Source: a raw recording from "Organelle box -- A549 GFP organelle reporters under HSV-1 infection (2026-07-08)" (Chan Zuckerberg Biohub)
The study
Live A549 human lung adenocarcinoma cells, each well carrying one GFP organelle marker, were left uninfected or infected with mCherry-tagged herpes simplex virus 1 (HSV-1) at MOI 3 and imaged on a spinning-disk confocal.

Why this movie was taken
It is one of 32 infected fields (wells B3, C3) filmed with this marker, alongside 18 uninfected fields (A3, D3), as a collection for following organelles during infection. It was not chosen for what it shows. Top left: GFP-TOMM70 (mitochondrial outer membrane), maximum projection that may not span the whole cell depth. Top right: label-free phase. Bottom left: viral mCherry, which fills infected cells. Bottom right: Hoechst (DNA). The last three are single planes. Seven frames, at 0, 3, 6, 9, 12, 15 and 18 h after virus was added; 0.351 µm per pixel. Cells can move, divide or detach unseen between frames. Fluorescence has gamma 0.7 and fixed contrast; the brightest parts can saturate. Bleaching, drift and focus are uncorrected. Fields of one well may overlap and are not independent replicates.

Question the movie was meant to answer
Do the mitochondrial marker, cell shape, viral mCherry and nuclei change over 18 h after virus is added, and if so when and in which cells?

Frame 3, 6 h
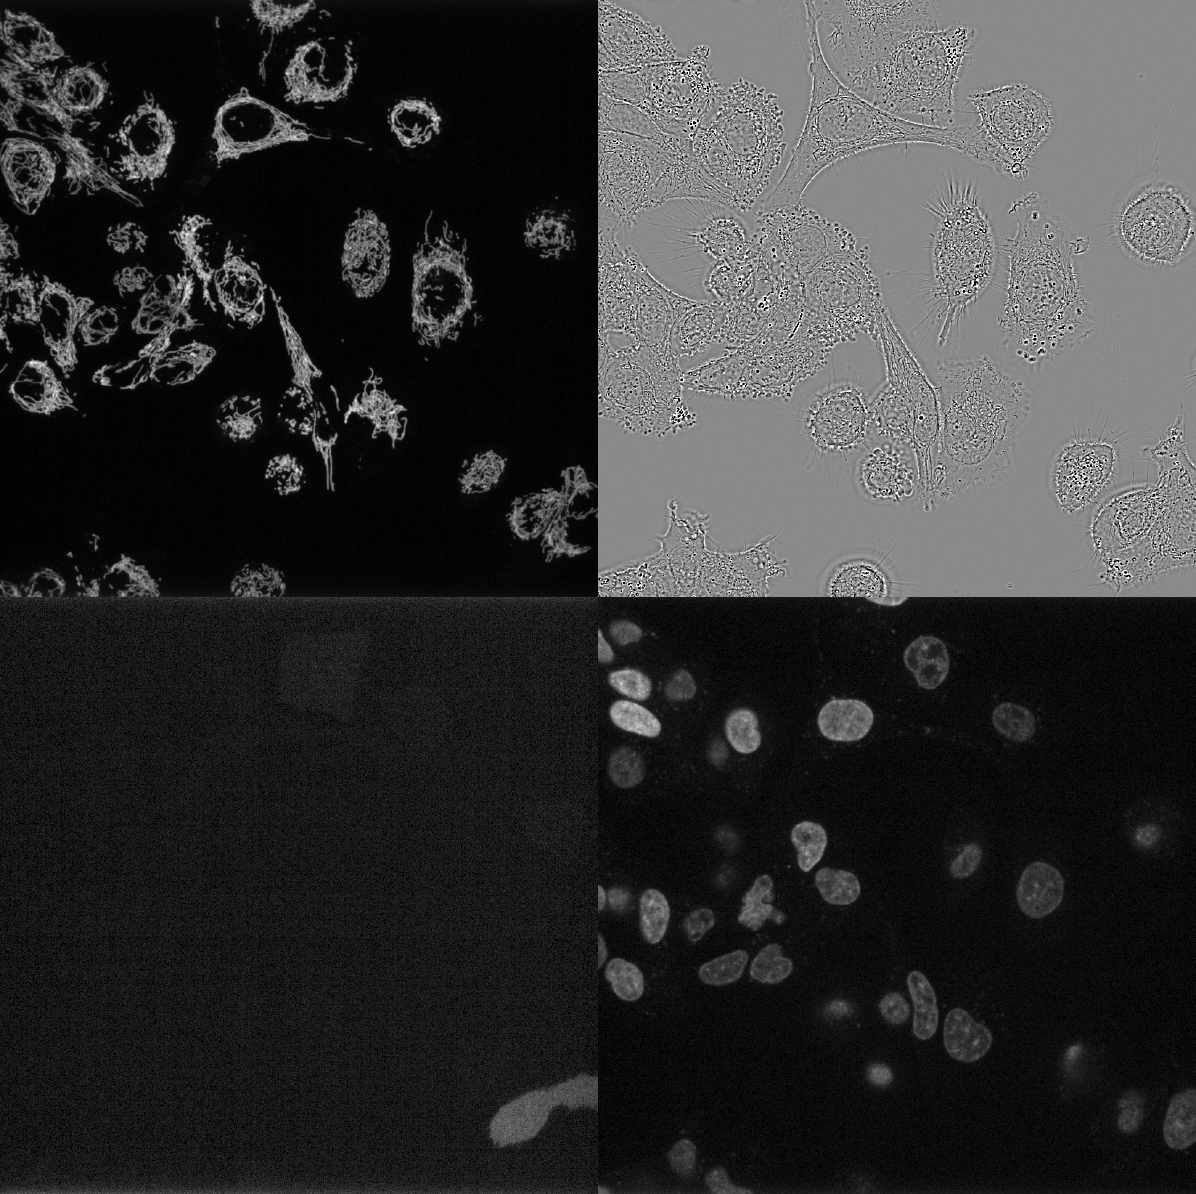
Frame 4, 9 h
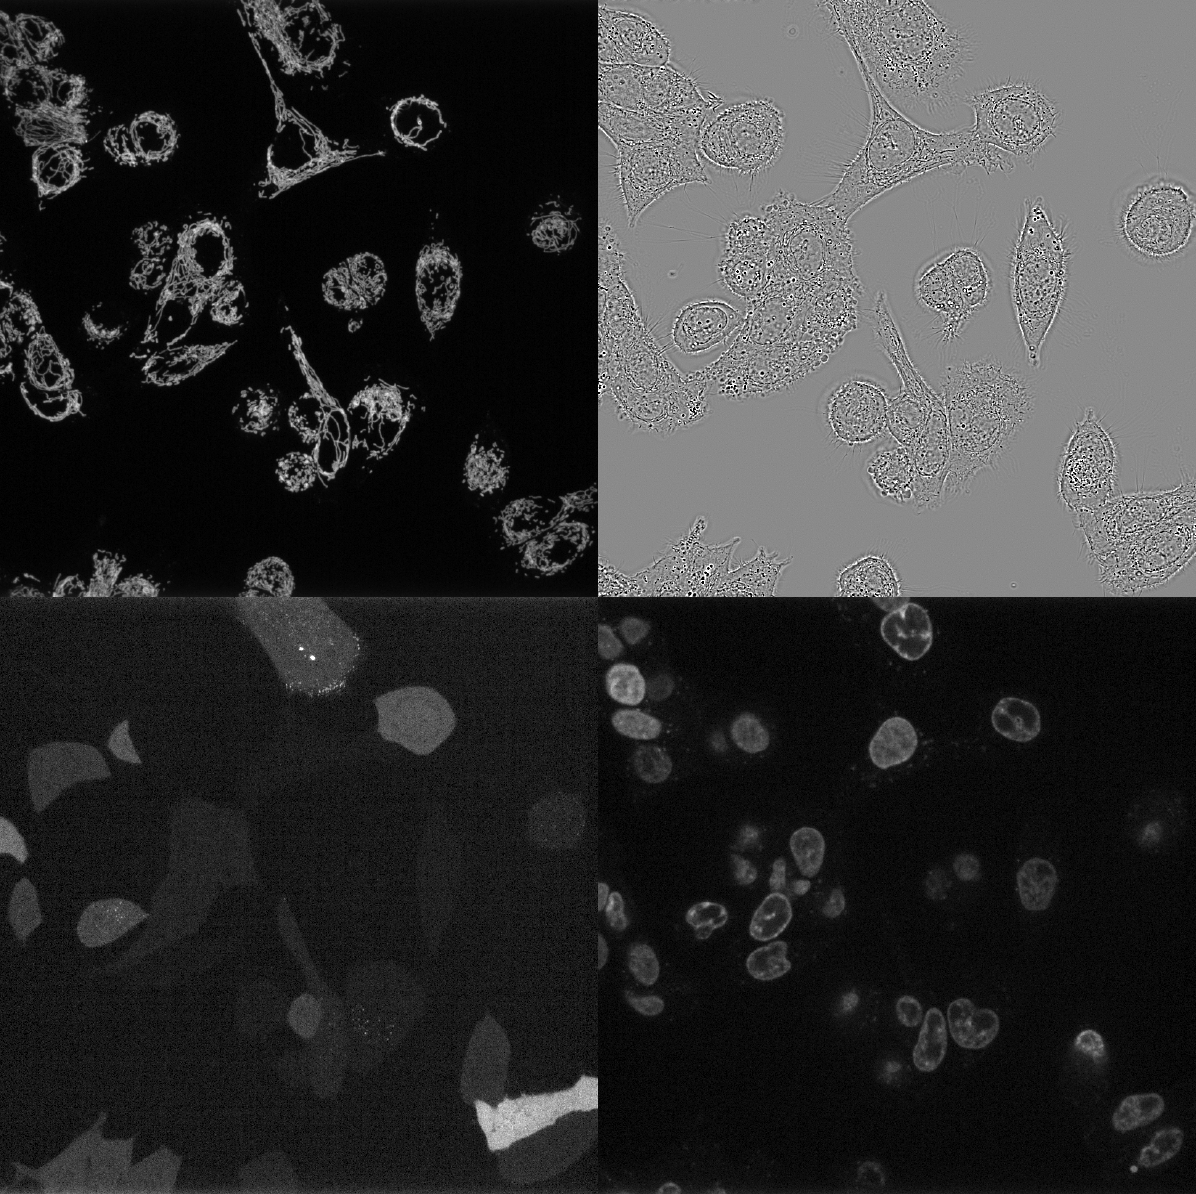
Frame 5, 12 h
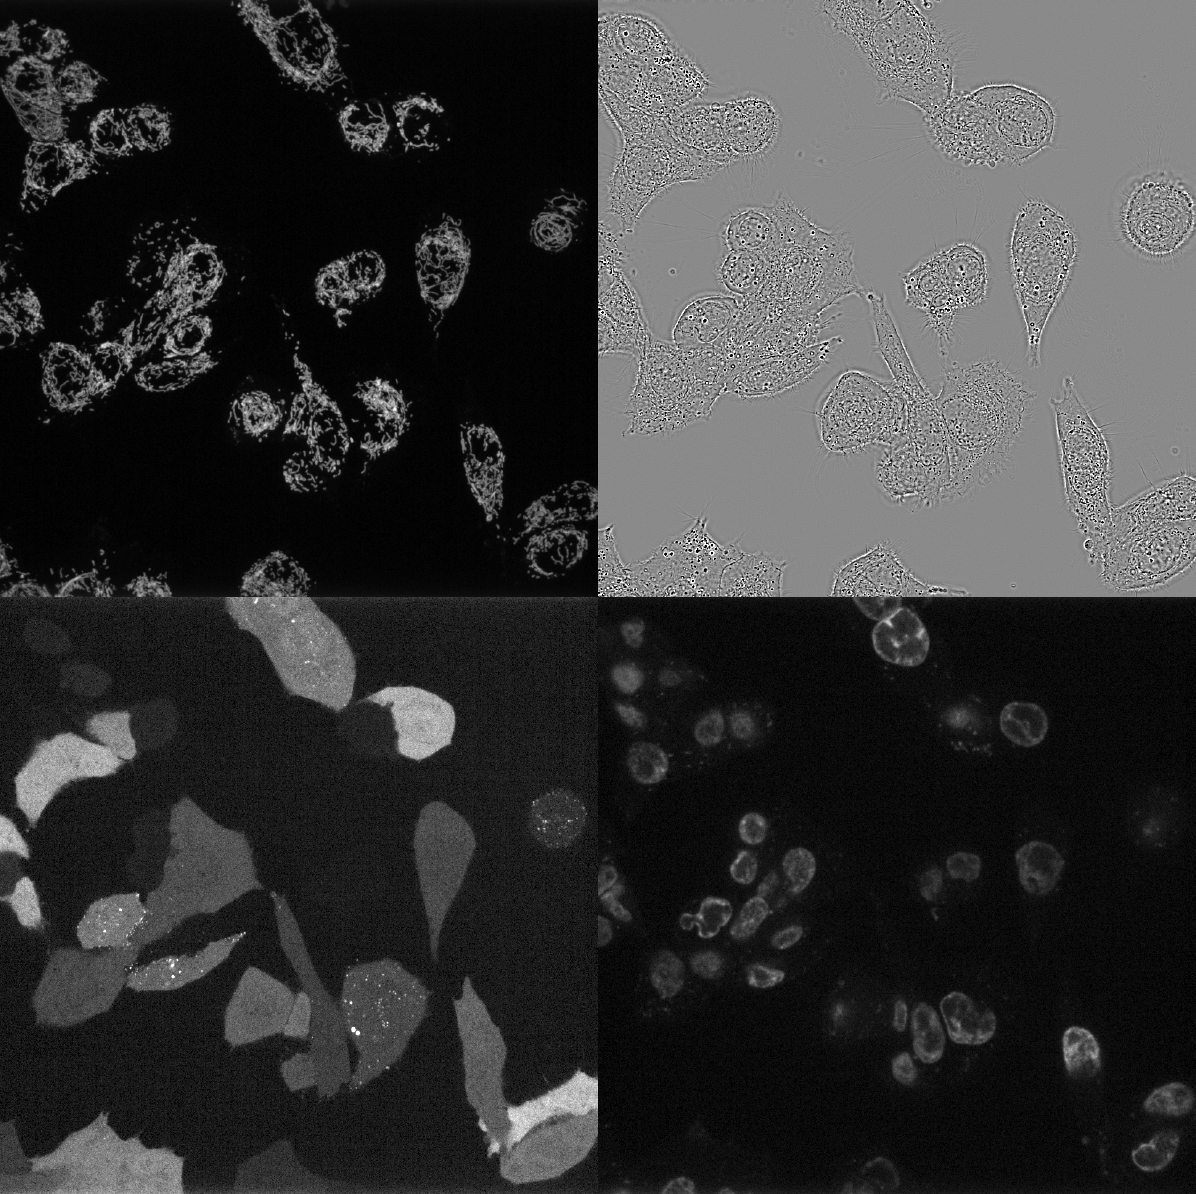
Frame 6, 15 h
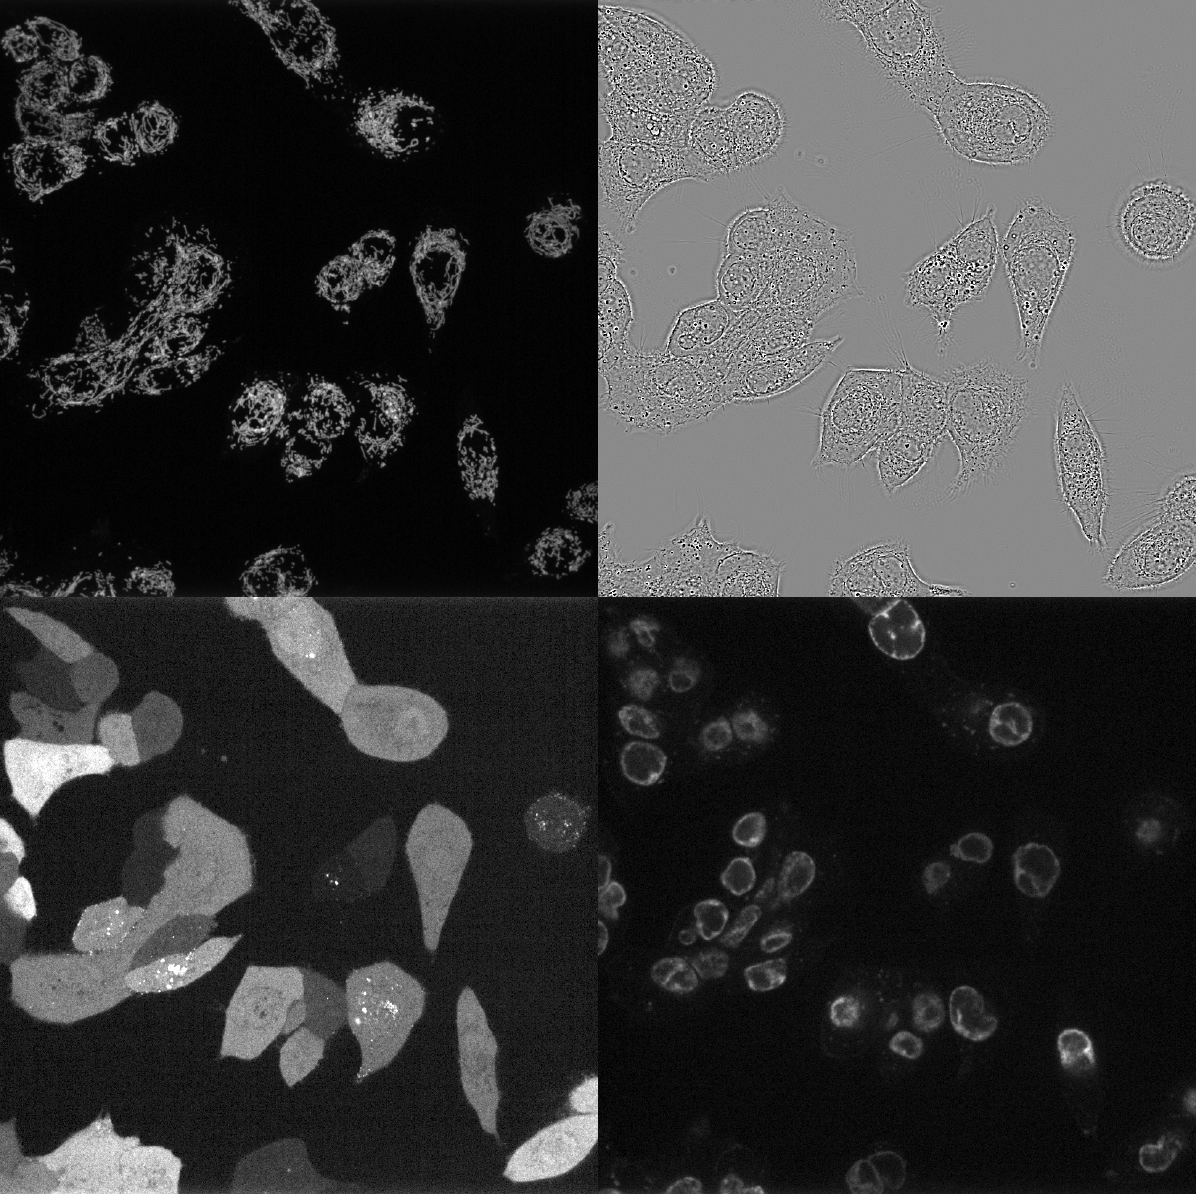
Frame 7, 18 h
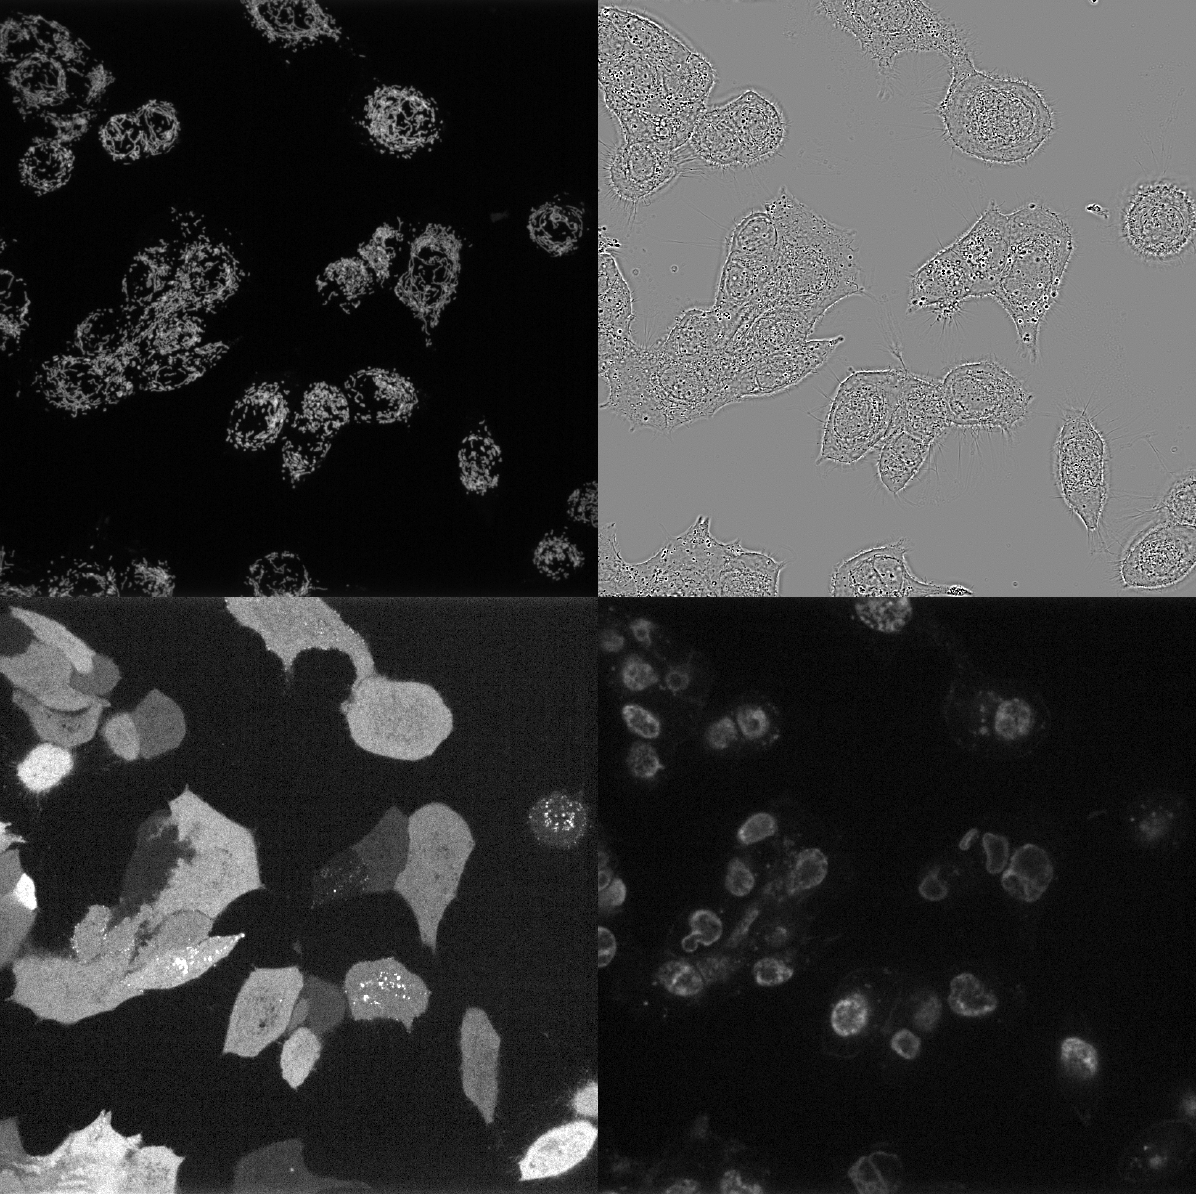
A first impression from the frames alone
A bright and a dim cell merge into one evenly labelled cell. At 12 h a sharp mCherry step separates a bright from a much dimmer cell. At 15 h one smooth outline covers about their joint area with even mCherry and one mitochondrial mass. HSV-1 glycoproteins can fuse cells, but marked fusion is typical of syncytial strains, so frequent fusion here would bear on the reporter strain or on A549. Sharing would also let mCherry and virus products enter a weakly expressing cell without its own expression. Engulfment or overlap is less likely but possible, since only one nucleus is clear at 15 h.

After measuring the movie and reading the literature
Two infected cells merge and share viral label
In one of four infected fields, a bright herpes-infected cell and its dim neighbour became one outline between 12 and 15 hours, with the bright label falling to about the level expected from mixing; this most likely means they fused, but a second nucleus was never clearly seen.

What cannot be tested comes first. There is no membrane marker, mCherry and Hoechst are single planes, three hours separate the frames, and a second nucleus is never sharp after the change. The claim rests on one pair of cells in one of four infected fields.

HSV-1 glycoproteins can fuse membranes, but infected cells rarely fuse (stated in PMC5962101). At 12 h a bright and a dim cell lie side by side, about 18-fold apart in mCherry, with separate mitochondria and a sharp border. At 15 h there is one outline and one mitochondrial mass. With one threshold at both times, area changes by +3% and integrated mCherry by +6%. Mean mCherry is 332 against 307 predicted from mixing. The bright cell falls to 0.69 of its earlier level while the field median rises 1.72-fold; outside the pair 0.4% of interior pixels drop below 0.75.

Mitochondrial GFP, a maximum projection, goes from 676k for both cells to 745k. This is weaker than it looks: an unrelated pair changed by 29% over the same interval. It still makes loss of the dim cell unlikely, since the bright cell alone had 288k. The two dim cells that appear below at 15 h were already there in GFP and Hoechst.

Several measurements pull the other way. Integrated mCherry barely rose while expression elsewhere was climbing. The label is not fully even at 15 h. The dim cell's nucleus was already blurred at 12 h, and only a faint patch remains near the sharp nucleus at 15 h. Single-plane sampling could have distorted the mixing arithmetic, and overlap or engulfment could hide outside the plane. I put fusion at about 80%.

The first reader saw the merger correctly. Two extensions fail. Frequency is not supported: a detector that finds this event finds no comparable one in three other infected fields, and two candidates here were rejected. The detector would miss fusion between equally bright cells. Transfer without the dim cell's own expression is not shown, as it was already weakly positive. Viral cause is inferred; uninfected fields lack mCherry and cannot serve as a control for mixing.

The record has no paper and does not name the strain. The nearest paper I opened, PMC10675736, reports an isolate with only a small portion of membrane fusion in fixed Vero cells. What is left as new is a single live example in A549. The archive's GFP and phase stacks could test overlap and engulfment.

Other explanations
1. Bright cell spread or slid over/under the dim cell, membranes intact (about 9%). For: single planes, three-hour gap, dim nucleus out of plane, mCherry integral nearly flat. Against: overlap should shrink the joint area (it was +3%); one perimeter in phase.

2. Engulfment/entosis (about 6%). For: one sharp nucleus; a bright lobe partly wraps the dim cell at 12 h; a mild 15 h dip where the dim cell lay. Against: no dark vacuole or enclosed ring at 15 or 18 h, and mitochondria form one continuous mass.

3. Dim cell left and bright cell expanded (about 3%). Against: mitochondrial signal rose to 745k, not near 288k. The two dim cells that appear in mCherry below at 15 h were already there in GFP and Hoechst at 9 and 12 h, so they are not the missing cell.

4. Focus, bleaching or display (about 2%). Single-plane sampling could distort means and integrals, and drops like this occur at 15-18 h in several areas. At 12-15 h they were almost absent elsewhere.

5. Non-viral fusion, or a reopened sister-cell bridge: a cause within the fusion reading, not separable here. The cells had separate nuclei and mitochondria at 9 h but already touched by a process.

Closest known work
Nearest: PMC10675736 (opened, passages). Isolates HB94 and HN19; HB94 makes strong syncytia, HN19 only a small portion of membrane fusion. Same: low-level HSV-1 fusion. Differs: fixed Vero, MOI 0.01, 24 h; no label mixing followed live.

PMC5962101 (opened, passages): wild-type KOS or 17 form syncytia in Vero with salubrinal, scored at 12-18 h; states that cell fusion rarely occurs in HSV-1 infections. Differs: drug-induced, fixed.

PMC10892784 (opened, passages): ANG gB is hyperfusogenic in a luciferase assay with transfected glycoproteins.

PMC13556964 (opened, passages): review of syncytium-forming HSV-1; the passages returned did not mention A549.

PMC7948757 and PMC5676043, opened: HSV-1 fluorescence imaging; no relevant fusion passage was returned.

Left as new: one live example, in A549, of an unequal pair of infected cells sharing label within three hours.

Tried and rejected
A detector hit at 9-12 h, (494,524), is a retracting bright cell overrun by a neighbour. A join between the merged cell and the upper flat cell at 18 h: an mCherry dip remains at the neck (311 between about 440 and 460), so not accepted. Large cells at lower left have similar mCherry when they become continuous, so mixing is untestable. The multinucleate outline in C3_0 may have been so beforehand. Several 15-18 h drops fit focus or retraction. A count of touching unequal pairs gave 57, 59, 66 and 42 at 12 h in the four infected fields (224 in all), but the segmentation gives more pairs than regions and was not validated, so I give no fusion rate. The detector needs a large drop and matching rise and would miss fusion of equally bright cells.

